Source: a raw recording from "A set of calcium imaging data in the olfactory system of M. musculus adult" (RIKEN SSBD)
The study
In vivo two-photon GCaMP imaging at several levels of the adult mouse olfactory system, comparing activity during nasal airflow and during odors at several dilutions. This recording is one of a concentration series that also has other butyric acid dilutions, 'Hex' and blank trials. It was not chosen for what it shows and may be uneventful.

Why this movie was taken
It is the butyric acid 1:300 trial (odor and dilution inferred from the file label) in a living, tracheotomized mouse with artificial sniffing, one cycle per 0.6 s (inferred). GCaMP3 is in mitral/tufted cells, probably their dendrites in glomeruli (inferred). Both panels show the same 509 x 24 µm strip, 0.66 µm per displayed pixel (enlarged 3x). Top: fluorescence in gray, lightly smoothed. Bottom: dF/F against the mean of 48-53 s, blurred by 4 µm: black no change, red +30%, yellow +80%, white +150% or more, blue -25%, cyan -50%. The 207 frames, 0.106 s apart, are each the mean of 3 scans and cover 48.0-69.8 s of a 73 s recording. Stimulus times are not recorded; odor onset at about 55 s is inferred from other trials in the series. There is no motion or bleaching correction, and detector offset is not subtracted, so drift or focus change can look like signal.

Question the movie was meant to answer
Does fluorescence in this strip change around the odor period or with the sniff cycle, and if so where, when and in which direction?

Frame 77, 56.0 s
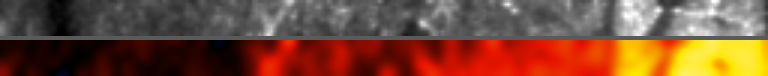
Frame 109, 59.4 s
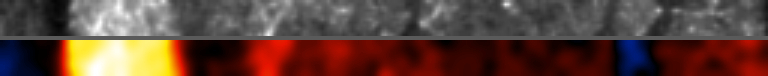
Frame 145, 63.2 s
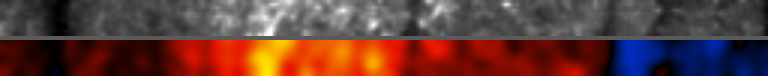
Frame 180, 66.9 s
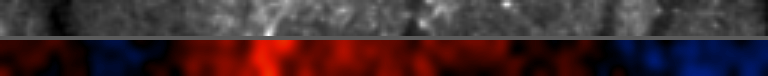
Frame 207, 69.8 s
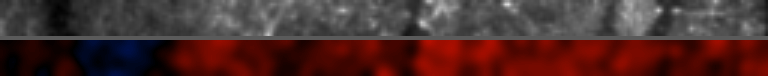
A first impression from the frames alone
After post-odor suppression the compact domain gives larger pulses, earlier in the sniff. Seen: the domain sits 15-20% below baseline near 63 s, then pulses from 64.8 s and reaches about +37% at 68.4 s, against swings of about 12% before odor. From the notes: its lead over the neighbouring tufts grows from about 60 to about 150 ms, and this recurs after weaker butyric acid but not in the blank. Inference: one odor exposure leaves a glomerulus-specific gain and phase change. Sensory axons recovering from adaptation with raised mechanical sensitivity, reduced presynaptic inhibition, or rebound excitability could do this. Residual odor at a level this sensitive glomerulus can detect is a serious alternative, because stronger drive also advances response phase.

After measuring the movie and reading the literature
After odor, one glomerulus pulses earlier and larger
After a roughly six-second butyric acid pulse, one small spot in a mouse's olfactory bulb is first suppressed and then pulses about twice as strongly and about 0.1 s earlier in each sniff than before the odor (3 of 3 butyric acid trials, 0 of 2 control trials), but lingering odor could explain this as well as a lasting change in the nerve cells.

What was not tested comes first: there is no airflow or odor trace, no clean-air flush and no presynaptic recording, so the cause is open. What is seen is firm but comes from one mouse, with one trial per condition.

The compact domain (K), probably one glomerulus, is strongly excited by butyric acid, collapses below baseline while odor is still on, and re-emerges after it ends. After 66 s its sniff-locked pulses are about twice the pre-odor size, and its lead over the neighbouring tufts grows from 54±22 to 144 ms. This happens in 3 of 3 butyric acid trials (+90, +79, +148 ms) and in 0 of 2 controls (blank +3, Hex -18), against a null spread of 20 ms. K's pulses after Hex are small, so that control is weak for timing. The independent colour panel agrees, and a synthetic doubling of amplitude gives no shift, so rendering, averaging or gain does not produce it.

Two details sharpen the finding. The timing change precedes the gain: K is about 100-120 ms early at 62.3-64.5 s while suppressed. Gain and timing also separate: the right-end domain (R), driven as early by butyric acid, ends with larger pulses but 0-10 ms of advance, and Hex drives K to pulses of similar size without advancing it. The effect is not perfectly confined: the far-left domain advances by 20-35 ms in all three butyric acid trials.

Residual odor is the leading account (about 50%, inference). Even 1:8100 excites K fully, and butyric acid drive enters early in the sniff: onset 200-225 ms before the C rise, post-odor K pulses 140-147 ms before. K's pre-odor lead is larger in the butyric acid files than in the blank, compatible with carry-over. Several measurements oppose it: the advance does not weaken over 27-fold dilution, pulses grow instead of fading, K is delayed rather than advanced late in the odor, R's timing is already back to its airflow value, and another domain with a lingering Hex response does not keep its odor timing. An after-effect in clean air fits these points but has no direct support, and stays near one in three.

The probable source paper (Iwata et al. 2017) was not openly readable and may show this. The nearest paper opened, PMC7378796, reports phase advance in mitral cells during odor; what is left as new is an advance that outlasts the odor pulse in one domain. No such report was found in ten searches. Presynaptic imaging with a clean-air flush or an airflow pause would decide.

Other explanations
1. After-effect in clean air (receptor-axon recovery or altered airflow sensitivity, presynaptic disinhibition, mitral/tufted rebound). About 33%; no test of it was possible. For: the advance appears at about odor offset, during suppression, before gain rises; it does not weaken with dilution; R's timing is back at its airflow value. Against: no clean-air proof; published habituation after longer odor reduces responses (PMC4585128); the small FL advance (20-35 ms in 3 of 3 butyric acid trials vs +8 and -2 in controls) suggests some influence is wider than one glomerulus.
2. More drive always means earlier firing in K. About 5%. Against: in Hex at 56-61 s K has mean +56 to +64, amplitude 23-24 and timing -17 to -20 ms; in the blank at 56-58 s amplitude 19 and -12±10 ms. Odor-specific timing remains possible.
3. Lateral or feedback inhibition cutting the late part of each pulse. About 10%. For: advance during suppression. Against: the rise itself moves earlier and amplitude later doubles.
4. Motion, focus, sniff clock or processing. About 2%. Against: C2, C1 and R keep their timing to within 22 ms of each other, and the phase map steps at K's borders. For: mean shift reaches 0.78 px (about 0.5 µm) in the 1:8100 movie, and focus was not measured independently.

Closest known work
Nearest opened: PMC7378796 (passages read): during odor, mitral cells advance their sniff phase while tufted cells change rate. Same: timing and strength dissociate, as in K vs R. Differs: during odor, spikes of single cells. What is left as new: an advance that outlasts the odor in one glomerulus-like domain, with a neighbour changing gain only.
PMC8059884 (passages read): glomerular glutamate shows adapting, suppressive and slow-return responses; authors raise odorant sorption/clearance. Differs: no post-odor advance in passages read.
PMC11908152 (passages read): the most sensitive mitral/tufted glomeruli are often non-monotonic with concentration. Differs: no post-odor sniff phase in passages read.
PMC4585128 (passages read): habituation after 30 s odor lowers glomerular responses for minutes, mainly peripheral. Differs: opposite sign of gain.
PMC6397952 (passages read): mitral/tufted cells code concentration decrements. Differs: spike count per sniff.
PMC4672005 (passages read): latency shifts with concentration. Differs: during odor.
PMC8474650 (abstract opening only): the bulb contributes to adaptation.
From memory only: Patterson et al. 2013, odor afterimage in the bulb; a check did not find it.

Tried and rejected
Could not be run: clean-air flush, odor/airflow trace, weaker butyric acid trial, recording past 69.8 s; file 40 was refused.
Rejected causes: duplicate frames; global sniff-clock drift; sine-fit or gain artefact (rise times; synthetic injection); grey-panel rendering (colour panel gives the same shift); more drive in general (Hex and blank).
Processing: averaging 3 scans gives 5.7 samples per sniff, and the same sampling recovers injected shifts to about 10 ms in the main movie and 10-22 ms overall. The 4 µm blur affects only the colour panel. The excerpt ends at 69.8 s, so neither peak nor recovery is known. The saturated odor peak is not used.
Against a simple story: FL also advances slightly (35, 28, 20 ms) in 3 of 3 butyric acid trials. The blank is not silent: K and R rise at 55-61 s. K's pre-odor lead itself varies between trials (18 to 54 ms in butyric acid, about 0 in the blank), so part of the 1:8100 change is a lower starting value. Domains with weak pulses (L, B) could not be tested for phase.

